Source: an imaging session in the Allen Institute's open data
# One drop of water rearranges inhibitory activity in visual cortex for half a minute

This mouse gave up on its task after 13 minutes. For the rest of the hour it sat mostly still in front of a flashing screen, and whenever it had ignored ten changes in a row, the apparatus gave it a free drop of water. That turned the session into a repeated experiment on rousing an idle cortex.

Each drop was drunk in two or three seconds, but the inhibitory neurons of primary visual cortex took about half a minute to settle. Half of them, most densely in the deeper planes, became more active. A smaller, mostly superficial group fell quiet. Their visual signals changed little: the cells identified the gratings, and signalled changes between them, whether the mouse was responding or not.

Two other things stand out. Only one cell in nine responded strongly to a flash, while most carried a shared ripple at three times the flash rate. And when the flashes stopped, activity climbed as high as it did during running, although the mouse stayed put.

## The circuit and the experiment

Cortical inhibitory neurons come in several families. Parvalbumin (PV) cells inhibit the cell bodies of excitatory neurons, and somatostatin (SST) cells inhibit their dendrites. VIP cells mainly inhibit other inhibitory cells. Lamp5 cells, which include the neurogliaform cells common in layer 1, spread slow inhibition near the surface. PV and SST cells become more common with depth.

Here all the families were targeted with the fast calcium indicator jGCaMP8s, with nothing to tell them apart. Every family assignment below is therefore a guess. The account rests on 744 cell bodies with usable signals in one adult male mouse, in a column 400 µm wide. They lay in eight planes from 36 to 310 µm deep, spanning roughly layers 1 to 3, each imaged 9.5 times a second. Activity is given as percent change in fluorescence (ΔF/F), and differences in it as points.

The mouse was at an early stage of learning to detect changes. One of four gratings flashed for 0.25 s every 0.75 s, 4,801 times in all. On 303 occasions the grating turned by 90 degrees, and a prompt lick earned water. Of these changes, 26 came with a free drop and are not scored: the first five, and 21 after runs of misses. About 20 s without gratings came before and after the task.

In the first 13 minutes the mouse reported 28 of 32 changes, though it also licked after 32% of comparable unchanged flashes. Afterwards it reported 25 of 245. It ran for only 43 s in the whole hour.

## A drop raises one group of cells and lowers another

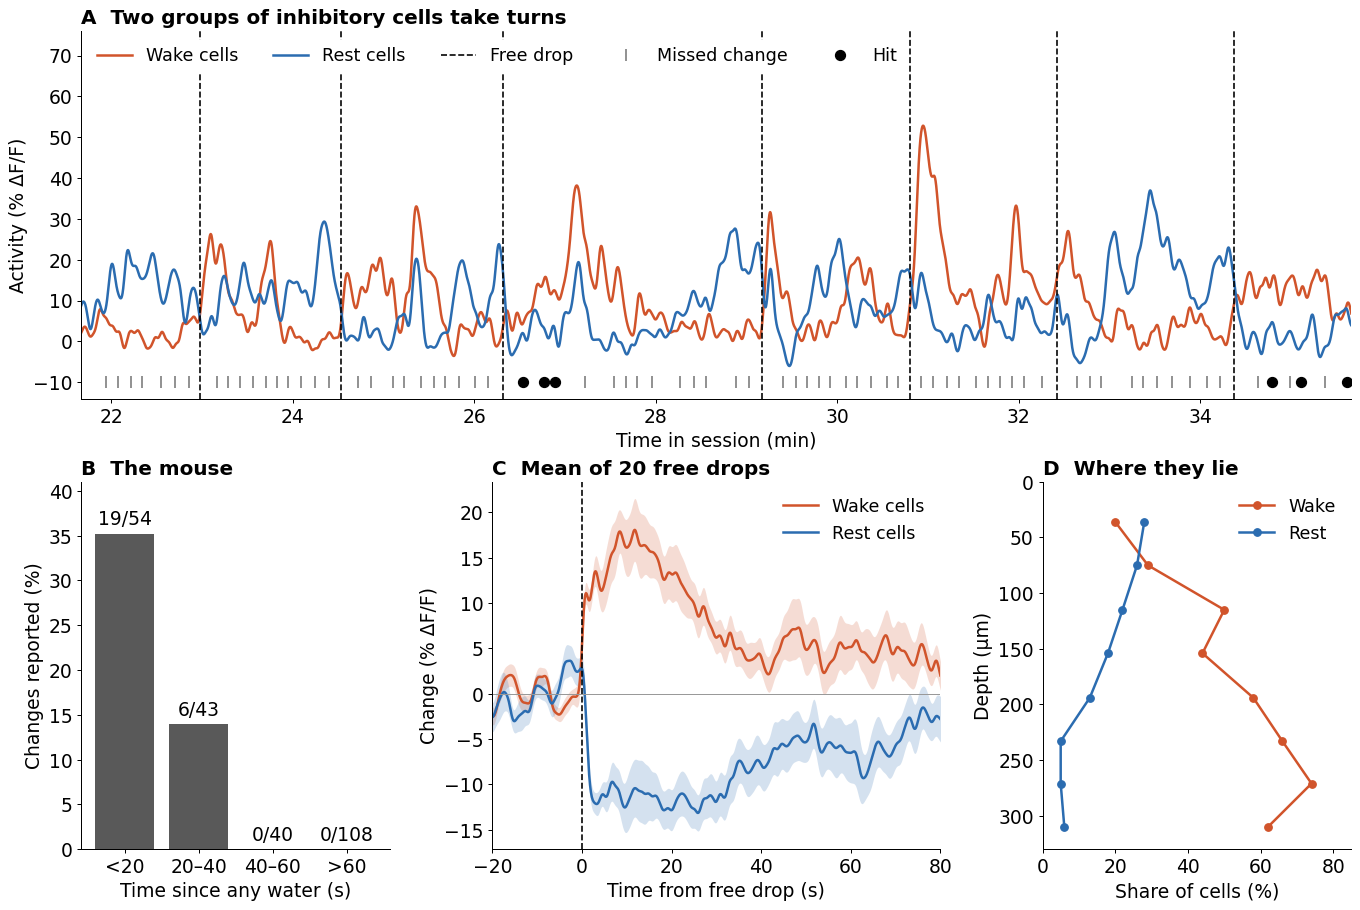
Once the mouse had lost interest, it worked only in the wake of water (panel B). Within 40 s of any drop, free or earned, it reported 25 of 97 changes and licked after just 4% of comparable unchanged flashes. Beyond 40 s it reported none of 148. Nine free drops restarted it, and since each hit earned more water, hits often came in streaks.

The inhibitory population moved on the same timescale. Twenty free drops could be followed in full. Between 5 and 25 s after them, 393 cells (53%) were reliably more active than before and 106 (14%) were reliably less active. I call these two ends of a continuum wake cells and rest cells, without implying that the mouse ever slept. On drops not used to classify them, wake cells rose by 15 points and rest cells fell by 11 to 12. Wake cells rose on 19 of the 20 drops, and rest cells fell on 18.

The switch was quick and the return slow (panel C). Rest cells completed their fall within 2 s. Wake cells peaked at about 11 s. Wake cells were halfway back by 28 s and rest cells by 44 s. Further earned water prolonged the state: after the 11 drops that stood alone, the halfway times were 20 and 34 s.

Movement may account for much of the rise, but not for the fall. The mouse fidgeted after drinking, and its movement peaked at about the same time as the wake cells. They rose by 22 points after the seven drops that prompted a brief run, and by 11 after the others. With no licking and almost no wheel movement for a second either side, wake cells were still up by about 6 points and rest cells down by 13.

The grating change that came with each drop does not explain the switch, since changes without water were followed by only a small drift the opposite way. A general dimming of the tissue is ruled out too. The mesh of processes around rest cells brightened slightly while their cell bodies dimmed.

The probable cause is a surge of arousal, carried by a transmitter such as acetylcholine or noradrenaline that affects cell types differently. Reward is known to activate VIP cells across the cortex (Szadai et al., 2022, eLife). No pupil measurement was available, and this session cannot separate the effect of reward from that of being roused.

## The two groups are layered, and they are not mirror images

Rest cells made up 25% of the cells in the three upper planes (36 to 115 µm) and 5% in the three lower ones (233 to 310 µm). Wake cells ran the other way, from 35% to 68% (panel D). The gradient held among the cells with the cleanest signals. A drop thus shifts the balance of inhibitory activity downward through the cortex.

Genetically identified interneurons offer candidates for the rest cells. In visual cortex, one neurogliaform subtype and a putative layer 1 VIP type are most active in quiet, synchronized states (Bugeon et al., 2022, Nature). If the rest cells are neurogliaform, a drop might lift slow inhibition from the top dendrites of excitatory neurons, where feedback arrives. That is a guess, and the match is imperfect. The same study found that PV basket cells also favour quiet states, yet few deep cells did so here.

Wake cells seem to mark the passage out of idleness better than they mark steady work. During the opening 13 minutes, when the mouse performed best, they averaged only 8% ΔF/F. That is nearer their level in long lulls (5%) than their level after later drops (19%), although comparisons across an hour are vulnerable to drift.

Rest cells followed engagement more closely. They were low both in the opening minutes (7%) and after drops (5%), and high in the lulls (16%). The exception was the rare bouts of running, when they averaged 19%, so they are not a simple gauge of idleness either.

The mouse reported 17 of the 82 changes that arrived when rest cells were quietest, and 1 of the 82 when they were most active. But the cells added little to a forecast based on the time since water. Among changes within 40 s of a drop, neither group's activity distinguished hits from misses.

## A few deep cells follow the flashes, and most others ripple

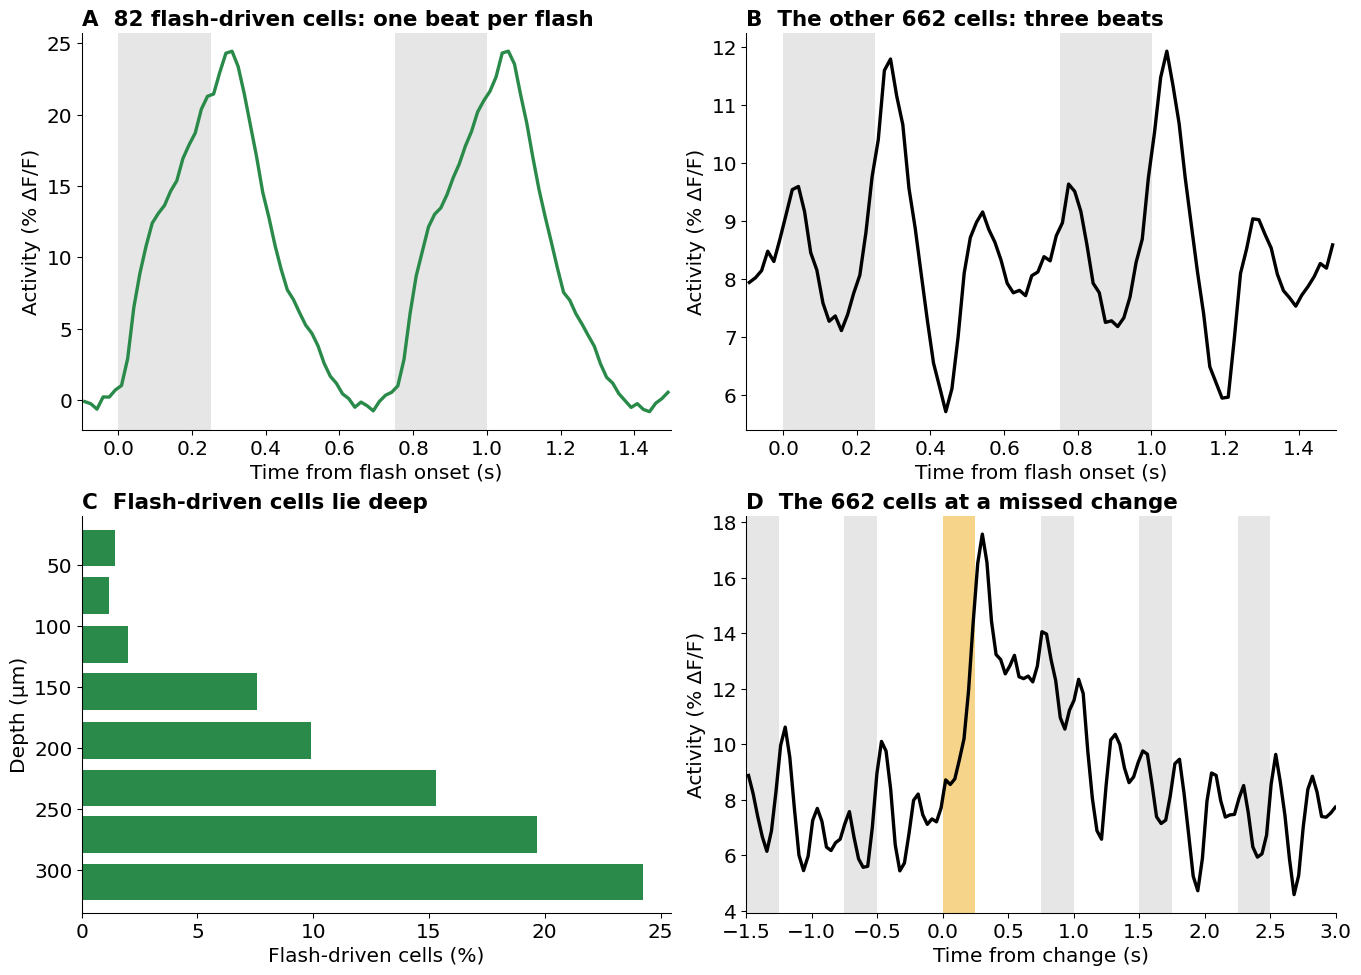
Only 82 cells (11%) rose by more than 10 points to repeated flashes of their best grating. These flash-driven cells began rising within about 50 ms and peaked at 0.3 s (panel A; grey bands mark flashes). They made up under 2% of the three upper planes and 20% of the three lower ones (panel C). Their depth and their excitation by large gratings suggest PV or SST cells.

They were broadly tuned: the worst grating typically evoked 58% of the response to the best. They adapted little. Their response was 22 points to a new grating and settled at 16 to 18 from the third flash on. It did not fade over the hour.

Of these 82 cells, 64 were wake cells and none was a rest cell. Yet a drop hardly changed their visual response, which went from 16 to 18 points, while it lifted their activity between flashes by 10. The drop mostly added a steady drive to these cells and did little to amplify what they saw.

The other 662 cells did something less expected. Their mean activity peaked three times per flash cycle, at about 0.04, 0.29 and 0.54 s after onset (panel B). That is a 4 Hz rhythm, produced by a stimulus that repeats at 1.33 Hz. Its largest swing was about 6 points.

The ripple was widespread, although it outweighed the once-per-flash beat in only about half of these cells. A 4 Hz component was detectable in 92% of all cells, and nine in ten of those kept within 30 ms of a common timing. Wake cells and rest cells, opposed over tens of seconds, both took part. It was about twice as large in the lower planes as in the upper ones. It was larger when the mouse was still than when it fidgeted (amplitude 1.8 against 1.3 points). It also grew from 1.3 to 1.7 points over the hour, as the mouse became quieter.

Stray screen light would have followed the square outline of the flash, and the ripple did not. The surrounding processes rippled at least as strongly for their brightness, and their glow may inflate its reach. But with all of that glow subtracted, about three quarters of the cell bodies still rippled in step. The ripple did need the stimulus. Without gratings, the 4 Hz signal fell below a tenth of its usual size.

Familiar stimuli are known to evoke oscillations near 5 Hz in mouse visual cortex (Gao, Lim and Chubykin, 2021, Journal of Neuroscience). The flash may suit such a resonance unusually well. Its onset and offset are 0.25 s apart, exactly one period, and the next onset comes two periods later, so every push arrives in step. A plainer account is that onset and offset each cause a dip and a rebound. A third dip at 0.64 s, long after anything has happened on the screen, gives modest support to true ringing. Varying the flash duration would decide between them.

## The circuit registers the changes that the mouse ignores

A new grating interrupted the ripple (panel D; the yellow band marks the change). The dip that normally follows flash onset became a rise, and the dip after offset stopped well above the usual level. Activity stayed raised through the blank interval, for about a second in all. The ripple was back at full strength by the next flash.

This response reached far beyond the flash-driven minority. Across 210 missed changes without running, 634 cells (85%) were more active than on the preceding flash, by 5.5 points averaged over all cells. The same comparison between two repeated flashes picked out no cell. Some of the rise reflects preference for one orientation, but 41% of cells rose whichever way the grating turned. The rise was still 4.6 points when the mouse stayed motionless.

It was also indifferent to the half-minute state. Missed changes evoked 5.4 points soon after water and 5.9 points more than a minute later, when the mouse never responded. Hits, which also brought licking and water, evoked 7.2 points, about 30% more than misses but a borderline difference. On held-out trials, the population distinguished a missed change from a repeat 88% of the time, where chance is 50%.

The identity of the grating was clearer still. A single repeated flash revealed which of the four was showing 99% of the time, even in the longest lulls. That includes telling apart gratings turned by 180 degrees, which presumably differ only in where their light and dark bars fall. The 662 weakly driven cells managed 98% on their own, so weak responses did not mean little information.

The likely source of the change response is a fresh, unadapted set of excitatory neurons, whose output many interneurons pool. Whatever failed during the lulls, the visual evidence was present in this circuit. The failure probably lay in motivation, or in how other areas used that evidence.

## When the flashes stop, inhibitory activity surges

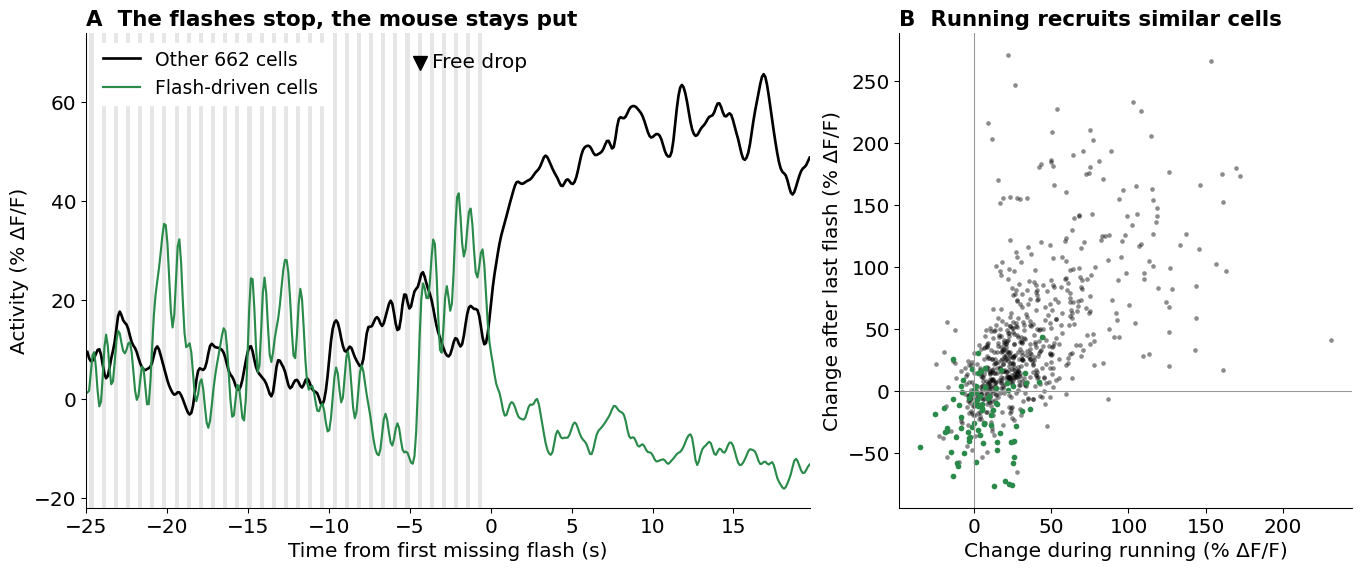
Within about a second of the first missing flash, much of the population surged, and it stayed high for the remaining 20 s of recording. Mean activity reached 46% ΔF/F, five times its task average of 9% and comparable to the 41% seen during running. The mouse was not running.

For 238 cells (32%), the closing 17 s exceeded every equally long stretch of the task. Such cells made up 42% of the two top planes and about 18% of the two deepest. The flash-driven cells did not join in. Their brightness stayed level while the tissue around them brightened, and with that glow subtracted, three quarters of them fell. The cells that surged were largely those that running recruited (rank correlation across cells 0.67). The pattern resembled the response to a drop much less (0.28).

VIP cells are known to be suppressed by familiar flashed images and to ramp up when an expected flash is omitted (Garrett et al., 2020, eLife). The surge may be that ramp with no next flash to cut it off. One plausible circuit has flash-driven SST cells holding down superficial VIP and Lamp5 cells every 0.75 s, and releasing them when the flashes end.

This happened only once, however, and a free drop had arrived about 4 s earlier. The other 20 drops raised mean activity to an average of only 14% at the matching delay, so the drop alone is an unlikely cause.

The blank screen before the task gave a much weaker version, favouring broadly the same cells (correlation 0.47). Once a brief burst at the start of imaging had passed, mean activity was 9%, against 4% in the first minute of flashes. The cells that later surged fell from 17% to about 1% when the flashes began, which fits suppression by the stimulus. The full surge probably needed something more, such as an hour of adaptation, a broken expectation, or release from suppression coinciding with arousal.

## Depth separates cells more than sideways distance does

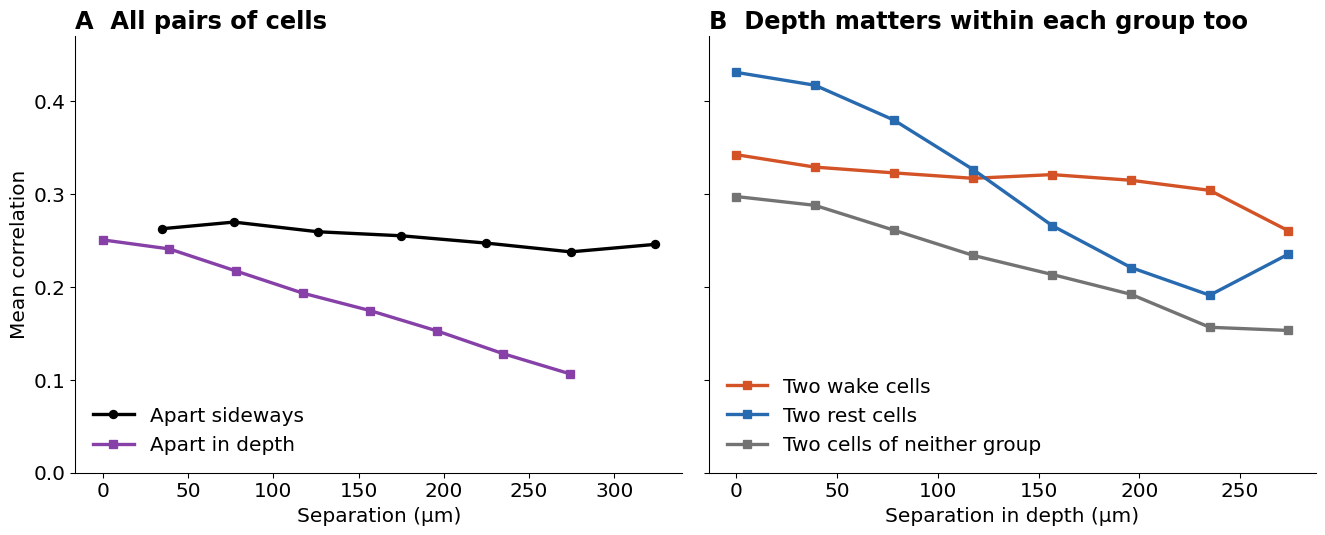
Apart from their average responses to the gratings, the cells fluctuated together. Neighbours in one plane had a mean correlation of 0.27. Cells about 270 µm apart sideways still had 0.24, but cells the same distance apart in depth had only 0.11 (panel A). The contrast persisted when the mouse was still.

Group mattered too. Pairs of wake cells or pairs of rest cells averaged 0.33 to 0.35, while pairs of one wake cell and one rest cell averaged about zero. Their opposition on slow timescales is presumably offset by faster input that they share.

Yet the changing mixture of these groups explains only about a quarter of the fall with depth. Wake cells stayed coupled through the column, slipping only from 0.34 to 0.26 over the full depth (panel B). Rest cells fell from 0.43 to about 0.2, and cells in neither group from 0.30 to 0.15. Part of the pairwise structure survived without gratings: the pattern of correlations resembled that in the task (about 0.35), though less than equally short samples of the task did (about 0.6).

In this one mouse, then, an inhibitory cell's group and depth said much more about its activity than its sideways position did. That is the arrangement expected if inputs spread widely sideways but differ between layers, or if each group contains different cell types at different depths. Molecular identification of these same cells would show whether the wake, rest and flash-driven groups really correspond to types.

